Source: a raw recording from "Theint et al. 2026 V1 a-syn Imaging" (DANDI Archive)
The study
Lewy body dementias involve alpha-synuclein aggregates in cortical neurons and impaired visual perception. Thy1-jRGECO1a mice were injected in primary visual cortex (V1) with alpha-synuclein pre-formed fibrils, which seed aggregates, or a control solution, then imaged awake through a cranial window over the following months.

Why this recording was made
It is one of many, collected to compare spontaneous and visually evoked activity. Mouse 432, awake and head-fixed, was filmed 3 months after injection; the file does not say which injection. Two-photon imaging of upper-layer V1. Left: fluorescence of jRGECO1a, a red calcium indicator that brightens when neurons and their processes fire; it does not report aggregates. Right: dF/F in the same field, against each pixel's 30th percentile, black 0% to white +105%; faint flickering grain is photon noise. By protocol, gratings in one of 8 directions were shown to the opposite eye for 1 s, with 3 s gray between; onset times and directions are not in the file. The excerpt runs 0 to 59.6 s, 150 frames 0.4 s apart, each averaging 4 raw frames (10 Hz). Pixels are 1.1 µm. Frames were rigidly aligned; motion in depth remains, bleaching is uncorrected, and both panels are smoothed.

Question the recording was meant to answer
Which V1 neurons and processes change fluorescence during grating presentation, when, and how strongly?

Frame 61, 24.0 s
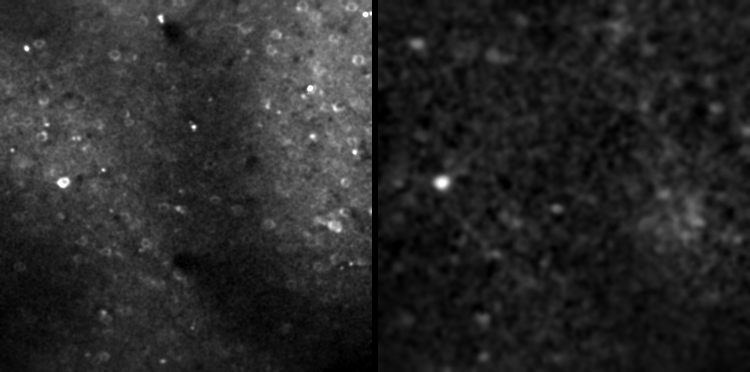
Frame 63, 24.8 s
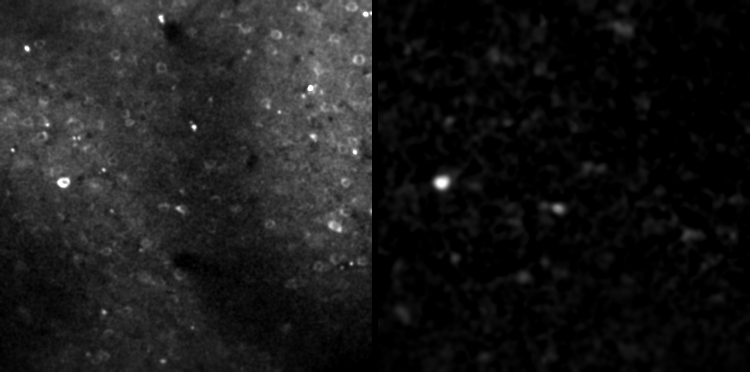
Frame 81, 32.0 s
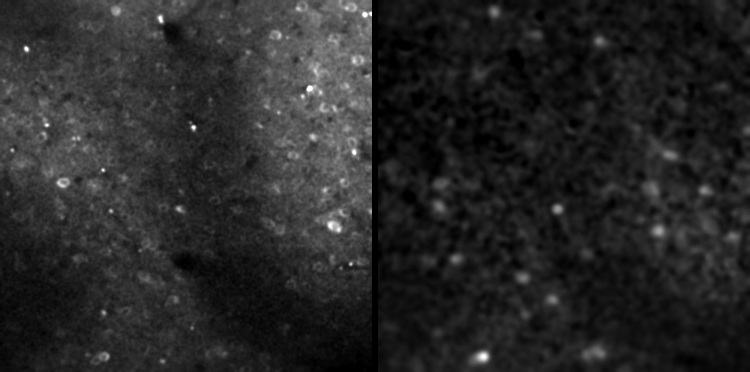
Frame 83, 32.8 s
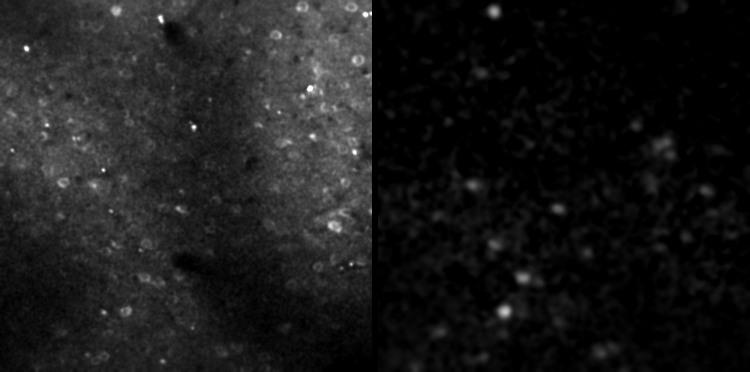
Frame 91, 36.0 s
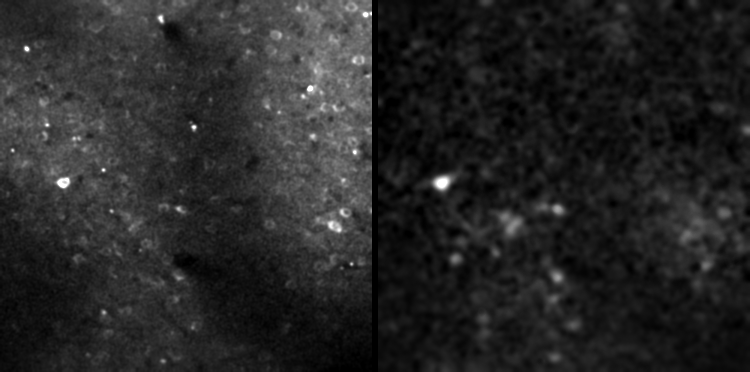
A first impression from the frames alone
The strand lights up independently of how bright its presumed soma is. Seen: a thin strand is visible at 24.0 and again at 56.0 s, 32 s apart. It is not evident at 27.2, 40.0 or 47.6 s, although the same soma is comparably bright or brighter, especially compared with 56.0 s. Established: back-propagating spikes carry calcium into dendrites, but dendrites can also have local calcium events. Inference: if the strand were simply back-propagation from this soma, it should be clearest when the soma is brightest. A stimulus-specific dendritic event, or an axon or dendrite of another neuron crossing near the soma, would explain the dissociation and the 32 s repeat. This questions the reading in Notes 7 and 17. Small depth shifts could also bring a thin process in and out of focus, and two events are few.

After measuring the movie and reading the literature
A thin process with its own visual tuning
A thin nerve process passing near a very active neuron in mouse visual cortex lit up in 4 of 15 stimulus trials, at the same two steps of a repeating eight-step cycle, and stayed dark in 8 of the 12 trials in which that neuron was active, so it probably belongs to a different cell, though its origin was never traced.

First, what could not be tested: no z-stack or label traces this process to a cell, frames average four raw frames, and grating order is not in the file. The claim is about one strand in one 60 s clip.

Near a very active neuron in mouse V1, a thin process about 53 µm long lights up at 24.0 and 56.0 s, as the reader said, on the same path and ending in a bright spot. It also lights up at 4.0 and 36.0 s; the spot gives exactly these four as its brightest frames of 150. That is 4 of 15 trials.

The population pattern repeats best after 8 trials in three of three grating movies and in none of three dark ones, so stimuli probably cycle in a fixed order (inference). The strand fires at two of eight steps, on both passes (lag-8 r=0.96). Because the path was chosen from one such pair, the fair test drops that pair: r=0.94, p=0.0055 for the strand, 0.85, p=0.051 for the spot. Each step was seen only twice.

The soma was active in 12 of 15 trials; 8 of the 12 lack the strand. Strand/soma ratio is 0.15-0.25 at the events and 0.02 in 20 other soma-bright frames.

Against this: all four events fall in soma-active trials (chance p=0.36), strand and soma correlate weakly (r=0.33), and frame 32 has a strand rise (z 3.1) in a blurred image. Image sharpness also repeats every 8 trials, and the frames with the brightest soma are less sharp than the events. So motion in depth, which alignment does not correct, could have produced part of the contrast. Yet 0 of 10 focus-matched soma-bright frames show the strand, regression leaves all four events, and the sharpness repeat is mostly another step. Averaging and projection make spill possible, but not the spot's four matching frames. In darkness the strand did not follow the soma, a weak test because it may have been out of focus.

So the dissociation is confirmed, and simple back-propagation is unlikely. The likeliest cause, about 75%, is a process of another neuron with its own tuning: no signal bridges the gap and the line misses the soma by about 15 px. A branch event of this soma stays possible (about 15%).

Nearest opened paper: PMC6974354, which finds tight soma-dendrite coupling and warns of overlapping dendrites. What is new is only this example. The source paper could not be opened.

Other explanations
1. Stimulus-specific branch event in a dendrite of this soma: about 15%. For: soma active in 4 of 4 strand trials (chance p=0.36), weak correlation r 0.33. Against: no bridge, line misses the soma, 8 of 12 soma-active trials silent. A curved or out-of-plane connection would not be seen. Branch-specific events are rare in V1 layer 5.
2. Depth shift: about 6%. For: motion in depth is uncorrected, image sharpness also repeats every 8 trials (0.84, 0.96), and the brightest-soma frames are less sharp. Against: that repeat is mostly slot 3, not the strand's slots; events persist after regression; 0 of 10 focus-matched frames show the strand; strand vs local sharpness r=0.02. A local tilt is not fully excluded.
3. Constant-ratio back-propagation: about 2%. Against: ratio 0.15-0.25 vs 0.02, focus-matched test.
4. Noise or spill from active neighbours: about 2%. Against: four largest spot frames of 150, next 2.7; selection-free strand p=0.0055. For: selection-free spot p=0.051; bright cells nearby at frame 91.

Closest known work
Nearest: PMC6974354 (opened, passages): awake mouse V1 layer 5, soma, trunk and tuft under gratings and in darkness. Same: compares dendritic and somatic calcium. Differs: known cell identity; coupling high, branch-specific events rare; it treats overlapping dendrites of other neurons as a confound, the reading preferred here. Left as new: only this one unassigned strand.
PMC10192216 (opened, passages): mouse visual cortex; dendritic segments as own ROIs, elongated and often intersecting, with stimulus responses. Differs: parent somata not matched, other stimuli.
PMC5519560 (opened, passages): V1 neuropil, many axons and dendrites, carries grating responses. Differs: patches, not one strand.
PMC6879601 (opened, passages): L2/3 dendrite ablation leaves somatic tuning robust. Differs: no comparison with an unassigned process.
PMC6181368 (opened, passages): Thy1-jRGECO1a lines, gratings in 8 directions, somata analysed. Differs: no single-process analysis in passages read.
PMC8918919 (not opened, abstract): selectivity of LPN axons in mouse V1. Differs: thalamic axons; labelling in this line unchecked.

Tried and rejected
- "Two events, at 24 and 56 s": there are four; frame 91 (36.0 s) and frame 11 (4.0 s) were missed.
- One slot every 32 s: replaced by two slots (1 and 6 of 8).
- Chance or random-path p values alone: optimistic, as the path was picked at 61 and 141; selection-free tests added.
- "Focus was ordinary, so depth is excluded": too strong; sharpness also repeats at lag 8. Replaced by focus-matched and regression tests.
- Static strand in the mean image: no clear central ridge, so no trace to a soma.
- Parent soma co-active at 61 and 141: only the strand's own end spot stands out.
- Line detector over six movies: not specific, top hits mostly bright somata or aligned cells; strand scores 1.7-2.8, like chance hits (31 and 101 score 2.1 and 2.3). No count claimed. A first version gave no output.
- Two slots as opposite directions: not testable, order not in the file.
- Strand dip at 14-15 (z to -7): lower sharpness and bright cells in the flanks, not a biological decrease.

